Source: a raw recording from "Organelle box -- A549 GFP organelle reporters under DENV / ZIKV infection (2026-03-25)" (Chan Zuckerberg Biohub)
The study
Live A549 human lung adenocarcinoma cells, each well carrying one GFP-tagged organelle marker, are filmed in 3D on a spinning-disk confocal under four conditions: two uninfected replicate wells, Dengue virus and Zika virus. The collection allows organelle and cell appearance to be compared over time with and without infection.

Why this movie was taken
It is one uninfected control field (well A4) of the SLC3A2 set, which has 17 control, 9 Dengue and 9 Zika fields. Nobody chose it for what it shows. Left panel: GFP-tagged SLC3A2, a plasma membrane marker, as a maximum projection that may not span the whole cell depth (gamma 0.7, fixed contrast; the brightest parts can saturate). Right panel: label-free phase of the same field, one plane. Scale 0.353 µm per pixel. There are only 4 frames, at 0, 6, 12 and 18 h after the first frame, so cells can move, divide or detach unseen between them. Filming of the experiment began a few hours after virus was added to the infected wells; this well received none. Bleaching, drift and focus are not corrected, and fields of one well may overlap.

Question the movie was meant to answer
Without virus, do the SLC3A2 signal, cell shape and cell coverage change over 18 h, and if so how?

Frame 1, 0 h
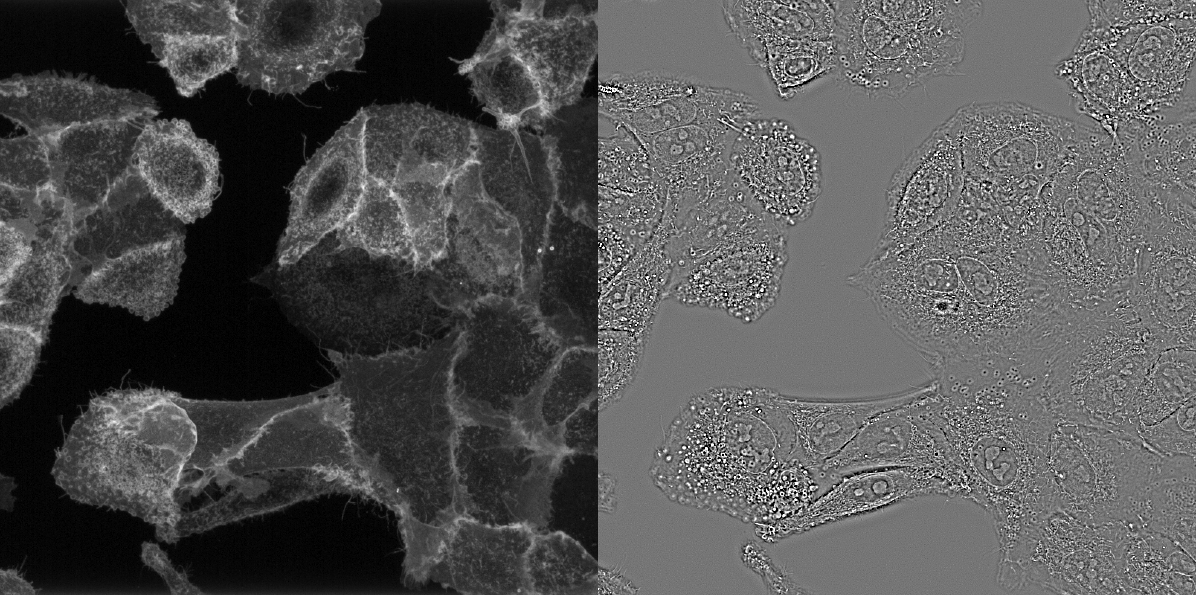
These A549 cells, a lung adenocarcinoma line with epithelial character, carry GFP on SLC3A2 (CD98 heavy chain). From other work, this single-pass glycoprotein brings amino acid exchangers such as LAT1 and xCT to the surface and supports β1-integrin signalling, so it links nutrient uptake to adhesion. With no virus in this well, the series tests how much surface signal, shape and coverage change through ordinary growth, migration and turnover.

The cells now form well-attached islands with open substrate between them. SLC3A2 outlines the cells, their fine surface projections and the thin fibres at free edges. It looks strongest along contacts, where two membranes meet and stand partly edge-on, so brightness there need not mean recruitment. Neighbours differ severalfold in signal: one broad, dim cell beside the gap seems to hold two nuclei in phase with no labelled border between them, suggesting a binucleate cell. Unequal expression probably explains much of this spread, though cell thickness also contributes.

Several cells at island margins are studded with small, membrane-lined rings that match round beads in phase. These are probably blebs, from stress or weak membrane-cortex attachment, so such surfaces exist without infection. Elsewhere, stretched cells bridge two groups, apparently under tension. One frame cannot show whether any margin is advancing.

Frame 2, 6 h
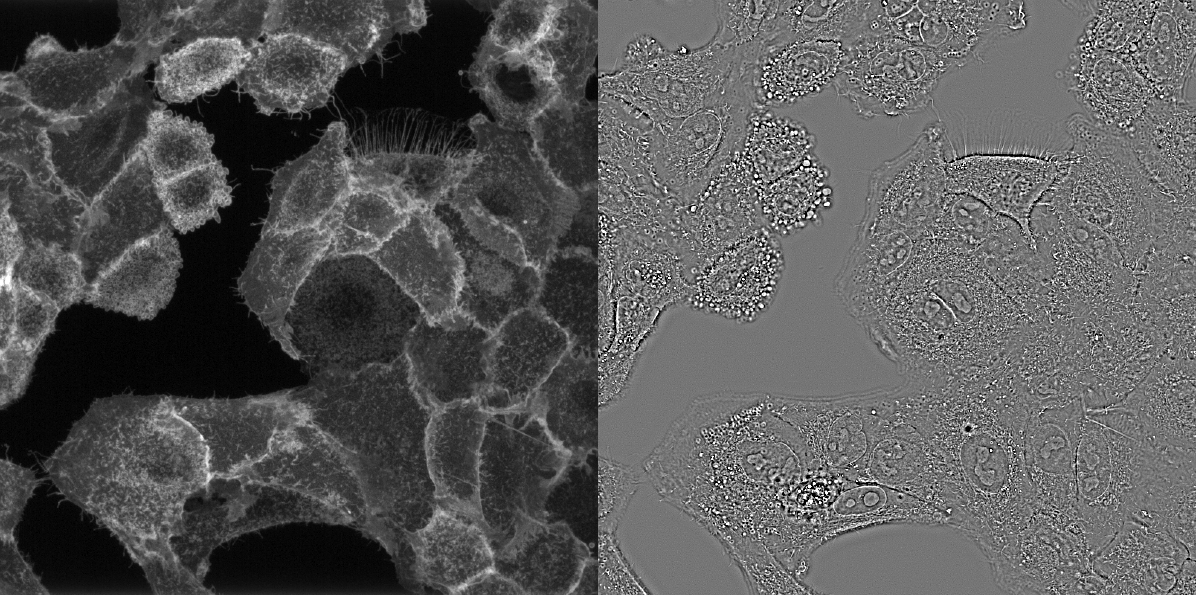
The cells keep rearranging without virus, and they now cover about 79% of the field against 70% at 0 h; growth is probably adding to their number. The single blebbed cell at the left island's edge is replaced by two smaller ones sharing a straight SLC3A2-lined border, most likely daughters of an unseen division; the elongated cell beside the gap may also have divided, since two nucleated cells now occupy its flank.

The central island's upper margin has pulled back by about 13 µm, leaving a comb of parallel membrane fibres whose tips lie near its former edge. These are probably retraction fibres, held by old adhesions while actomyosin shortened the cell into the concave, phase-sharp edge, rather than newly extended filopodia. Elsewhere margins spread: the lower-left cell has flattened, extended a point and lost the beads along its edge, though round granules remain over its body, so the bleb-like margin is reversible here. Other cells, including the two probable daughters, are more beaded than before.

The dim cell stays dim and unpartitioned around its two nuclei, supporting binucleation and a lasting expression difference. Typical SLC3A2 signal over the cells is about a tenth higher, within the field's own patchiness, while the flattening lower-left cell dims by about a quarter, so shape alters apparent brightness. The gap persists but is reshaped.

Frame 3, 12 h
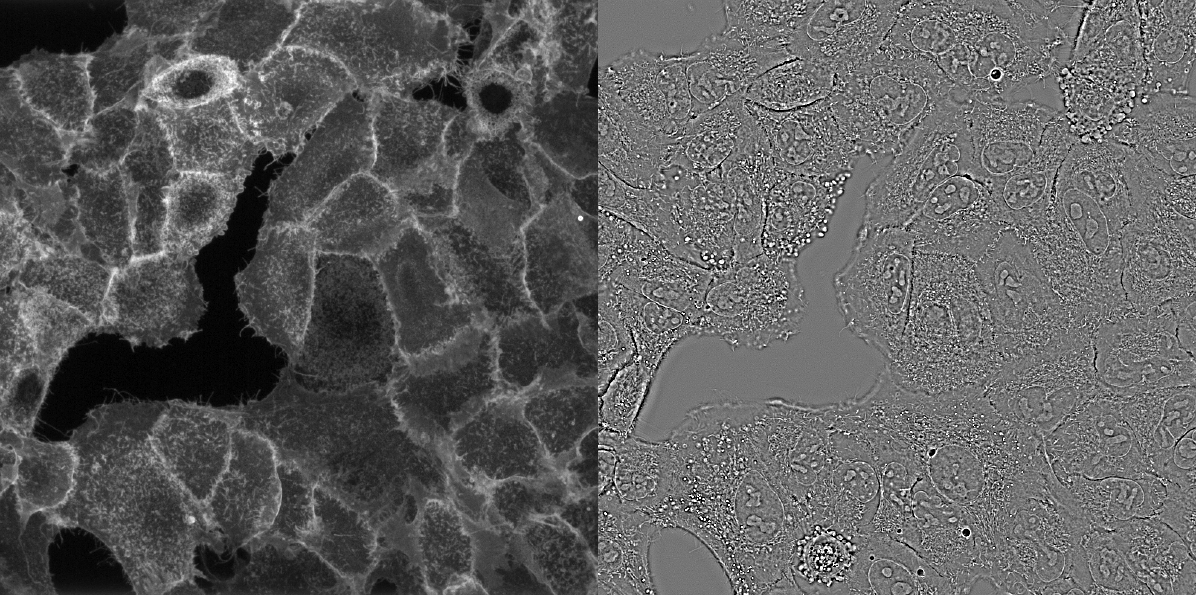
The islands are joining into a sheet as cells spread into open substrate, probably through Rac/Arp2/3-driven protrusion aided by growth; they now cover about 91% of the field. The space above the central island, where the retraction fibres stood, is now mostly occupied by cells meeting along SLC3A2-lined borders, so that pull-back was temporary. The lower openings have also largely filled. The main gap is now L-shaped: a narrow channel between the left and central islands and a broader limb beneath the left island. The central island's flank has barely moved, so closure is uneven. Six-hour gaps cannot separate migration from division.

Along the left island, several formerly beaded cells are flatter and smoother, strengthening the case for reversible blebbing there. Beading has not fallen across the field, however: one channel-facing cell and a cell near the upper right are still heavily beaded. The dim, apparently binucleate cell persists, narrowed between neighbours.

SLC3A2 covers more area mainly because more cells do; typical signal over the cells has also crept up, to about a fifth above 0 h, while the flattened lower-left cell is about half as bright as at 0 h. Two cells toward the top have bright rims around dark centres, the right-hand one already by 6 h, probably because their tops lie outside the projected depth rather than from protein loss.

A round, bead-crowned, poorly labelled body near the bottom is probably the beaded body that lay beside the lower-left cell at 0 and 6 h, now rounder and displaced by roughly 20 µm. It could be a dying, loosely attached or weakly expressing cell.

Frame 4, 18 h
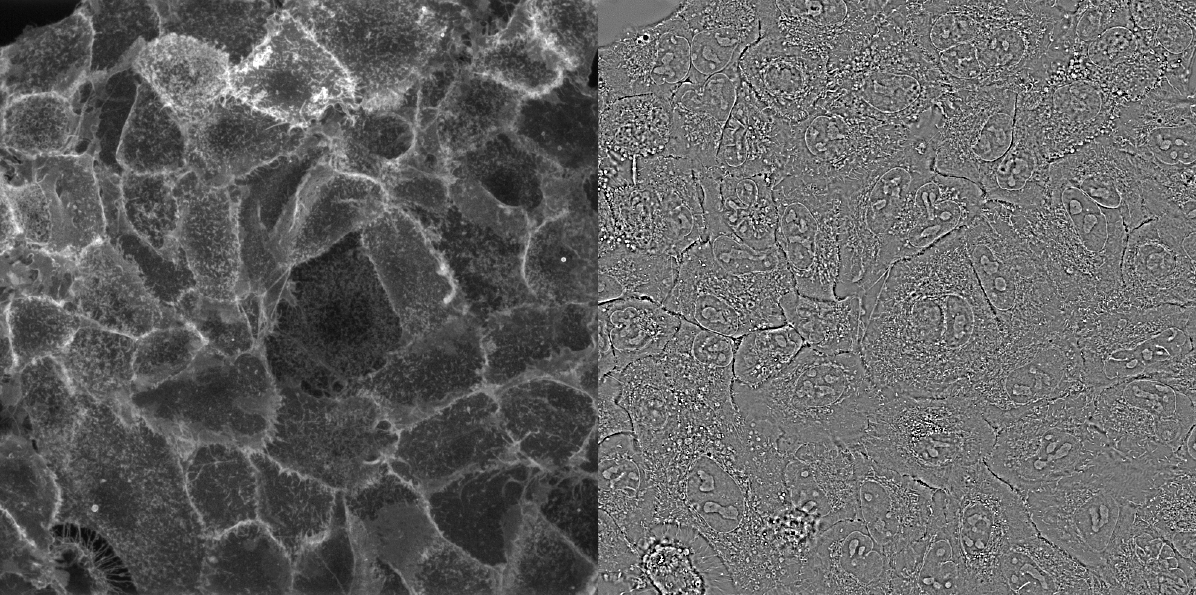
The cells have closed the gap and nearly completed the sheet, covering over 99% of the field and leaving only small openings at its margins. Where substrate lay bare at 12 h, several cells now meet along SLC3A2-lined borders, some of them small and compact. By rough count the field holds about 57 nuclei against about 37 at 0 h, so added cells, from division or entry, account for the closure without greater average spreading. The seam is still remodelling: membranes appear to overlap, and taut fibres run beside the dim cell. The neighbour that separated this cell from the channel has left that flank, perhaps moving upward and leaving the fibres as tethers. The dim cell keeps two nuclei but has widened into the vacated area, from roughly 30 to 45 µm across, so its earlier narrowing was reversible.

Both bright-rimmed cells near the top now show labelled membrane across their centres, fitting flattening into the projected depth. Beading has declined, although a cell near the upper right keeps a beaded border inside the sheet. The granular body near the bottom is blurred in phase while SLC3A2-labelled membrane continues across its position, so it probably lies out of the focal plane, above or below the sheet; death remains possible but unproven.

At the lower-left edge, a contracted, coarsely beaded cell occupies substrate that was open at 12 h, with fibres bridging the remaining gap to its large neighbour. It probably spread or moved in, then shrank back; mitotic rounding, detachment and death all remain possible.

Typical SLC3A2 signal changed by only a few percent since 12 h but is about a quarter above 0 h, a modest rise alongside a much larger gain in coverage and change in shape.

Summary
SLC3A2 marks the surface of these A549 cells, including their contacts and thin membrane fibres; from other work, it links amino acid transport to integrin adhesion (PMC10562705). At 0 h, the cells formed islands separated by bare substrate, and several marginal cells carried probable blebs. By 6 h, the central island's upper margin had pulled back about 13 µm from its adhesions, leaving a comb of probable retraction fibres, while other margins spread. By 12 h, cells had reoccupied that space and most of the lower openings, and several beaded cells of the left island were flatter and smoother. By 18 h, the gap between the left and central islands had closed behind labelled contacts, giving a nearly continuous sheet. Protrusion, migration and probably division filled the space: visible nuclei rose from about 37 to about 57 by rough count, but no division was caught and cells may also have entered the field. A dim, apparently binucleate cell persisted throughout, narrowing and then widening as its neighbours moved. A beaded, poorly labelled body near the bottom is probably present in all four frames; it may be a dying or loosely attached cell, but no death was seen to begin.

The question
This movie answers partly. Coverage clearly rose, from about 70% at 0 h to 79%, 91% and over 99% at 6, 12 and 18 h. Coverage also rose in three other control fields, from both wells, though none closed fully. Shape changed too, from partly beaded or stretched marginal cells to mostly flat, tightly packed polygonal ones, although some stayed beaded and one contracted, fibre-tethered cell appeared at 18 h. SLC3A2 covered more area, and typical signal over the cells rose modestly, by about a quarter over 18 h. That rise is not general: another field of the same well stayed level, and of two fields from the other control well one stayed level and one rose by nearly half. Within this field, the lower-left cell dimmed by more than half as it flattened. Changing cell mix, height and overlap could therefore explain the rise without more protein per cell; projection depth and bleaching also limit the reading, while saturation is negligible. One field cannot represent all the controls.

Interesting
First, the dim cell keeps two nuclei and weak SLC3A2 in all four frames. It may be a cytokinesis failure or fusion product with low reporter expression; its large spread area could also thin the signal. Binucleation is likely, its cause unknown. DNA and membrane staining, SLC3A2 antibody and faster lineage imaging would test this.

Second, beading does not simply fade as the sheet closes: it rises slightly at 6 h, persists at 12 h and is lower at 18 h, when a beaded cell still sits inside the sheet. Cells smooth out as they spread, so spreading may stabilise the cortex, or cells may recover from stress or division. Reversibility is fairly clear, the cause uncertain. Plating at several densities and imaging cortical actin with and without myosin inhibition would separate these, and infected wells should be compared at matched density.

Third, cells reoccupy the ground where retraction fibres stood at 6 h. After mitosis, daughter cells are known to respread along retraction fibres into their mother's footprint (PMC7614879), so residual fibres might guide this return too, but general gap filling could explain it. Confidence in guidance is low. Minute-scale imaging with an integrin marker, with fibres cut by laser, would test it.

